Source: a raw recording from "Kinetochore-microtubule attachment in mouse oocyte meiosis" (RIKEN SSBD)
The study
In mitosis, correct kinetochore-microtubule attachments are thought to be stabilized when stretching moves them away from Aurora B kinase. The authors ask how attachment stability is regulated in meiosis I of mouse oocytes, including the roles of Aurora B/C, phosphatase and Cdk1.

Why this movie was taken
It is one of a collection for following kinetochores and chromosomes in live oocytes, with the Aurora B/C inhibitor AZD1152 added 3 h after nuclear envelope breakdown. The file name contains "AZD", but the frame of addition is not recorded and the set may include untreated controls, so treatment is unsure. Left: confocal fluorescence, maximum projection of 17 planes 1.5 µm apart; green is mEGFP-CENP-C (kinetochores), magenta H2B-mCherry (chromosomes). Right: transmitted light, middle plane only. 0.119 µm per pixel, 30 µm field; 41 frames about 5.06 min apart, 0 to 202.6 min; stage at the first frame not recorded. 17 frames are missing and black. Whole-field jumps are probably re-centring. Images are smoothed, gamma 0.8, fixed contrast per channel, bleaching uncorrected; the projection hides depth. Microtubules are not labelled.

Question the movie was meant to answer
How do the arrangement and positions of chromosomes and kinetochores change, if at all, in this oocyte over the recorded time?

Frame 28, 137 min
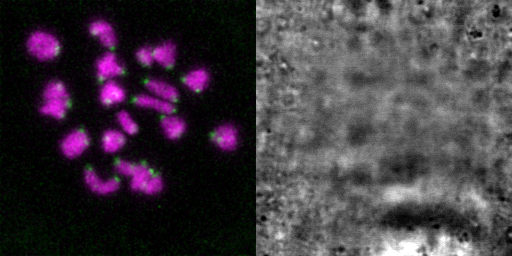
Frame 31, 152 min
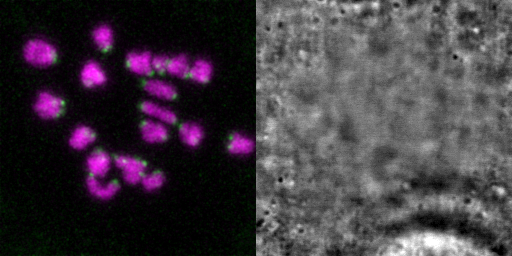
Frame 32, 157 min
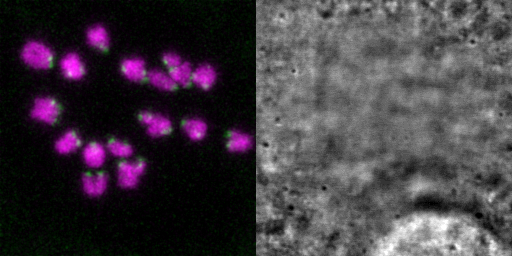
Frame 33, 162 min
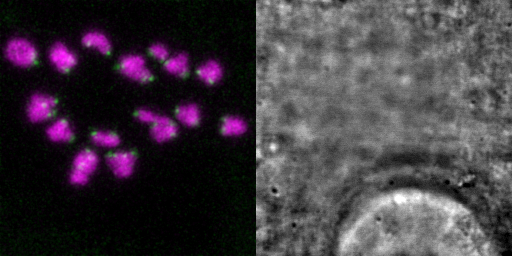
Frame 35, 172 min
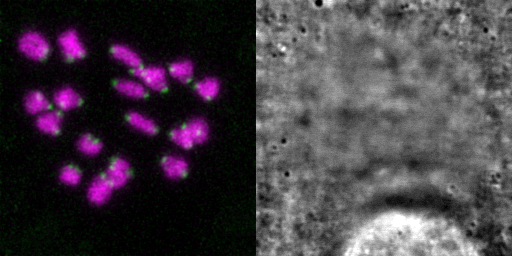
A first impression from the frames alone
Rods keep one common orientation from about 137 min, although the individual sets break up and re-form. Seen: rods with CENP-C at both ends lie in much the same direction at 137, 152, 157, 172, 177, 192 and 203 min (by eye, within roughly 15-30 degrees of one another), even while neighbours separate, slide together or move to other rows. My notes treated the 152-157 min breakup as loss of order, but only lateral packing was lost. The rod that joins the upper row at 157 min keeps nearly the same tilt. At 91 min the rods lay differently, and at 127 min two of them still crossed. Inference: a spindle axis may be set about 35 min before the recognizable stack, and bivalents could join or leave that axis one by one. That separates choosing an axis (early) from gathering on an equator (late). Only a few rods can be measured per frame, and the projection hides tilt.

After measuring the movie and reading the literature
Stretched chromosome pairs share one direction before plate
In one maturing mouse egg cell, stretched chromosome pairs in the flattened image pointed much the same way for about an hour without collecting into a plate; of two others that did form one, in only one did the shared direction clearly come before gathering began.

What cannot be tested comes first: 3D axes and the spindle itself. The movie is a projection without microtubules or poles, so a spindle axis is inferred.

The first reader saw that two-ended rods keep one direction from about 137 min while their sets break up. In this oocyte that holds in 8 of 8 readable frames. The 52 hand-picked readings average -24 degrees, 43 within 15 degrees and all within 30. Spread within frames is 5-13 degrees, against 18-22 at 91-127 min. Direction survives the 152-162 min rearrangement, so only side-by-side packing was lost.

Picking was not blind. A measure without rod selection gives -11 to -21 degrees in 7 of 7 frames from 152 min, but is not significant at 137 min. Restricted to isolated chromosomes it is not significant in any of four frames from 137 to 162 min, and is in 3 of 4 from 172 min, though its angle stays at -7 to -25 degrees throughout. Automatic kinetochore pairing was noisy and only loosely agrees. Early rods are not random either, and their mean is already -15 to -28 degrees at 111-127 min. The change is gradual tightening.

The reader's inference was axis early, equator late. This film cannot test the second half: at 203 min chromosomes still spread more along the rods (7.3 um) than across them (5.2 um). Two other oocytes show both events. In L1 rods are aligned by 142 min while axial spread stays about 5 um to 172 min, then falls to 3.3 um. In L9 rods are not aligned at 121-157 min and are by 167 min, when the spread may already have been falling, although early cropping makes that uncertain. Direction before the start of gathering therefore stands in 1 of 2. L1 also had a different, lost direction at 91 min. L18 opens with a plate.

The best explanation is ordinary: bivalents pulled toward opposite sides stretch along already sorted microtubules, and gathering finishes later. Contact, eye selection and hidden tilt could contribute; projection can hide 3D scatter, though it does not by itself choose an in-plane direction. A lead of 35 min, and bivalents joining or leaving one by one, are not shown.

The source paper's text was not available. The nearest opened paper, with the same markers, takes the mean axis of stretched bivalents as the spindle axis (PMC4507009); another describes belt, stretching, then alignment (PMC12457643). A shared axis is therefore accepted biology. What is left is a possible lag, clear in one oocyte.

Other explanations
1. Projection and eye selection (about 12%): only in-plane rods look long, and picking was not blind. Projection hides tilt but does not itself favour one in-plane direction; the selection-free angle agrees. For this rival: isolated-object test weak before 172 min. 
2. Contact and packing (about 8%): neighbours align by touching. Against: distant pairs differ by 12.2 degrees versus 9.8 for near ones. For: tensor significance before 172 min needs touching groups. 
3. A few rods merely keep their pose, without a common axis (about 5%). Cannot be excluded by tracking, since 6 of 14 frames are black. 
4. Group shape or pixel grid (about 3%): in main the group is elongated along the rods, so touching chains may add to the signal. In L1 and L9 the final rods lie across the group; the measure follows image rotation. 
5. Drug effect (about 2%): timing as above; L1 and L9 form plates.

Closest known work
Nearest opened: PMC4507009 (Sakakibara 2015, mouse oocytes, 2mEGFP-CENP-C and H2B-mCherry). It defines the spindle axis as the mean inter-homologue axis of stretched bivalents and plots each bivalent's angle to it over time. Same: stretched bivalents share an axis. Different: studies age-related bivalent separation; in the passages read, it does not time shared direction against gathering. 
PMC12457643 (opened): bipolar sorting, prometaphase belt, stretching toward opposite poles, then stretched chromosomes align at the equator. Same: stretching before final alignment. Different: belt forms first. 
PMC10329006 (opened; C. elegans): orientation tracks bipolarization, measured apart from congression; holocentric, last 500 s before anaphase. 
PMC6063951 (opened): bivalents rotate 2-6 h after envelope breakdown in mouse. PMC3898714, PMC7253481, PMC11423871, all opened: no direct test found in the passages read. Kitajima 2011 was not available. Left as possibly new: only the time lag between shared direction and gathering, clear in 1 oocyte.

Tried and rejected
Ellipse fits: touching bivalents merge. Automatic kinetochore pairing: many false pairs. Near-versus-far test: contact not the main cause in hand-picked rods. Rotation control: no grid bias. Isolated-object, equal-weight test: went against order before 172 min. Hand rods in L1 and L9: L1 supports direction before gathering begins, L9 does not. Sharp onset at 137 min and a 35-min lead: not supported. Following single rods: not possible through missing frames.

